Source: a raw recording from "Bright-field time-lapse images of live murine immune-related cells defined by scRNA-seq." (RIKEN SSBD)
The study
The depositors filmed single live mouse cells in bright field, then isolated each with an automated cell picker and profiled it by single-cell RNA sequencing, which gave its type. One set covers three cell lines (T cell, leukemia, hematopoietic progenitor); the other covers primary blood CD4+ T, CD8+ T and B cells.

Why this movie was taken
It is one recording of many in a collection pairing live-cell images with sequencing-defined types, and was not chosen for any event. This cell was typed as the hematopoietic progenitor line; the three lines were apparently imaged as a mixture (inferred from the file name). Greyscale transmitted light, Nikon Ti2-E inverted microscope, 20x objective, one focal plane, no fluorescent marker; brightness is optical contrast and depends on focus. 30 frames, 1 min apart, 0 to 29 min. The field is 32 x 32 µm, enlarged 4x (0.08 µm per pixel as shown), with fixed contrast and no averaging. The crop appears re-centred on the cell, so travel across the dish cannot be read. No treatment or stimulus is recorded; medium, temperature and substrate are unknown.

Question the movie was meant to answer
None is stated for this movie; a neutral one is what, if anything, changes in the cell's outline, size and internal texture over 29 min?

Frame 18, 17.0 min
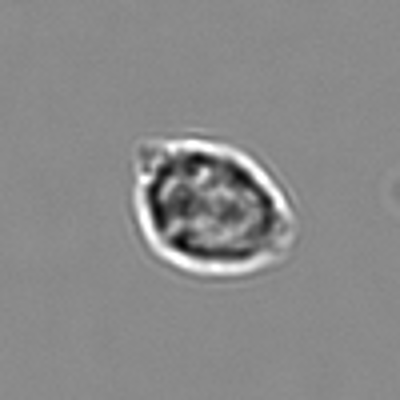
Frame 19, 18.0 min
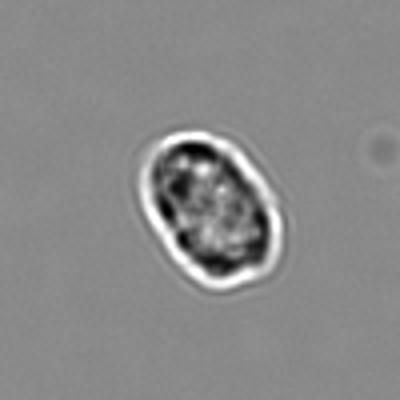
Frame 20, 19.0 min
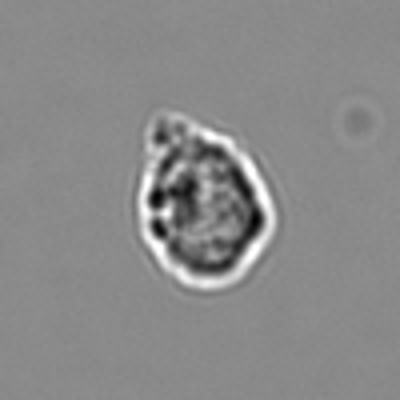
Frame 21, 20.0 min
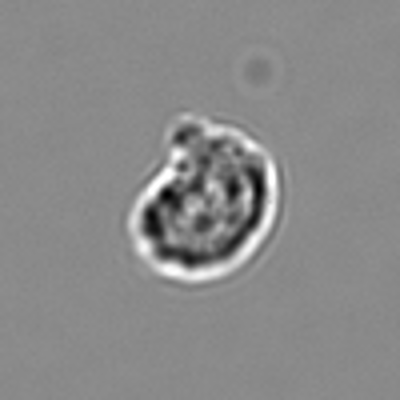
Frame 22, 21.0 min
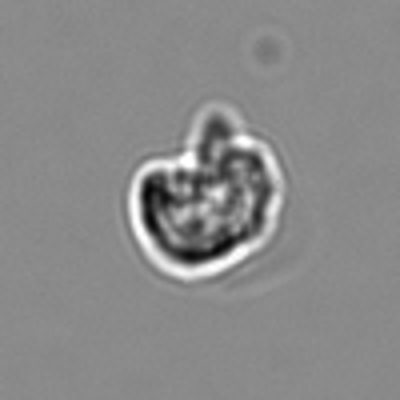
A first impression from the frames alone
A passing particle may reveal that the cell is migrating about 4 µm/min, and that the upper lobe lies at its rear. Seen: a small, defocused ring of nearly constant appearance shifts toward the upper left relative to the cell from 17 to 22 min. From 18 to 22 min it covers roughly 17 µm by eye, in uneven steps of about 2 to 9 µm per minute. The notes ignore it. Inference: the crop follows the cell, so if the particle is stuck to the dish or is dust in the optics, this shift is the cell's own displacement toward the lower right, otherwise hidden by re-centring. The speckled cap at 17 and 19 min and the lobe at 20 to 22 min would then sit on the trailing side. That would make them closer to a uropod-like tail than a failed front, and 'no stable front' would need rethinking. Weak points: a free particle of this size can diffuse or drift several µm per minute, the 18 min cell has no lobe, and the 22 min lobe has swung right of the inferred rear.

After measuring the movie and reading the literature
Passing speck exposes a cell's hidden travel
The faint speck that seems to drift past this one blood-progenitor cell stays put against the image background, so it is the cell that was displaced, by about 154 µm in a nearly straight line during a movie cropped to look stationary; whether it crawled or was carried cannot be settled from these images.

This blood-progenitor cell seems to stay in place because the depositors' crop follows it. The first reader saw a speck cross the corner of the crop and suggested that the cell, not the speck, moved. That is right as far as displacement goes. The tests needed to say why, simultaneous neighbours or uncropped frames, cannot be run on this material.

The speck shifts 1.8-9.0 µm per minute in frames 18-23, 17.0 µm over 18-22 min. The open weakness was that a free particle could do this beside a still cell. The background settles it. Its faint texture, with cell and speck masked, registers in 29 of 29 intervals, and 5 of 5 speck steps match its shifts to 0.64 px; none of 20,000 random pairings did so well. The same registration recovers the hidden track: 154 µm net, straightness 0.95, about 5.6 µm/min. This rests on one cell; 1 of 5 other movies also travels, 3 stay put and one is poorly linked.

Migration does not follow. The background is probably a camera or optics pattern, because another plate 6 movie shares part of it in both halves of the overlap, and the speck may be optical dust. Stage movement is therefore made unlikely by still cells in other recordings, not excluded. I lean to a weakly attached cell carried by flow or a slope, because the path is very straight although the cell stays round and puts out lobes at front, side and rear. Against this stand irregular steps and a thin arc on the leading side in two late bouts, which would suit crawling; in plate5_93 the similar arc trails.

The uropod reading is weak. The upper lobe is rearward at 18-20 min and on the rear flank by 22 min; over the movie 7 of 13 lobe frames are rear, 4 side and 2 front. A lobe that nearly held its place while the body advanced 9.3 µm looked promising, but only 1 of 10 lobe frame pairs shows tip motion under half of body motion, and the second episode moves with the body.

The record reports no tracks and no source paper was found. Uropods in blood cells, progenitor motility and tethered rolling are known. What is left is practical: two movies in this set, cropped to look stationary, hold recoverable tracks, so apparent drift of debris in such crops should be read as movement of the crop first.

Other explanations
Active persistent crawling (about 33%). For: the strongest faint halo sector, a thin arc in the frames viewed, lies 1-22 degrees from heading in 7 of 7 flagged frames (18, 22, 26-30). Against: these are about two independent bouts, frame 18 is doubtful, heading hardly varies, and in plate5_93 the flagged sector trails in 4 of 4 frames (142-169 degrees off heading; frame 16 there may be the neighbour). Lobes mark no stable rear. Untested: simultaneous neighbours, medium flow.

Stage movement or repositioning (about 10%). The speck cannot exclude it, since it may be dust in the optics. Against: 3 of 5 movies stay within 2.3 µm of their median position; in plate5_93 a neighbour moves about 0.4 µm while the tracked cell moves about 5 µm (one interval, crude fit). Neither was recorded with this cell, so it is unlikely, not refuted.

Freely drifting speck beside a still cell (below 2%). Refuted by 5 of 5 matched steps.

Upper lobe as a uropod (about 10%). It is rearward in 3 of 5 frames (18-20 min) and on the rear flank by 22 min. Over the movie only 7 of 13 lobe frames are rear, and lobe length does not track speed (rho -0.28, p 0.17).

Image-processing cause. Re-centred cropping produces the apparent drift of the speck; that is the finding. No averaging was done. Bicubic enlargement and compression could create texture locked to the crop, but that would give zero shift, whereas the shifts are large and match the speck.

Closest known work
Nearest: PMC2794375 (passages read): blood cells, including primitive ones, polarise with a uropod on chemokine. Same: rear lobe in haematopoietic cells. Differs: stimulated, marked cells with a defined front; here the lobe wanders and there is no marker.
PMC4649139 (passages read): HSPC tracks with speed and straightness in vivo. Same: progenitors are motile. Differs: bone-marrow niche, not a dish.
PMC5054523 (passages read): mouse EML progenitor line in transwells. Differs: population assay, no single-cell track in the passages read.
PMC4928115 (passages read): rolling neutrophils held by load-bearing rear tethers. Differs: high imposed shear, thin tethers, selectin surface.
PMC11355451 (passages read): image registration without fiducials to correct stage jitter. Differs: whole fields, found unsuitable for single cells.
PMC11081631 (passages read): automated imaging and picking; no migration.
Left as new: only the recovered track of this cell and of plate5_93 from re-centred crops; not a new biological mechanism.

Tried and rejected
Anchored lobe as a general behaviour: fails, 1 of 10 frame pairs and 1 of 2 episodes.
Internal texture to test rolling: best-rotation r 0.33, no better than in some still cells.
Lobe length against speed: not significant.
Shared flow across plates from speed profiles: 0.36, p 0.057, not relied on.
plate6_60 as simultaneous drift control: rejected, probably another recording.
First neighbour fit in plate5_93 failed (rms 4-7 px); the refit is still crude.
Debris in plate5_93: one spot is stable within about 0.5 µm over frames 2-4 and two others over two frames each; fits in frames 11 and 12 were captured by the cell edge.
Ring fit of the speck in three frames was degenerate and replaced by template matching.
Speck on dish or in optics: untested, because no other movie was shown to cover that camera area.

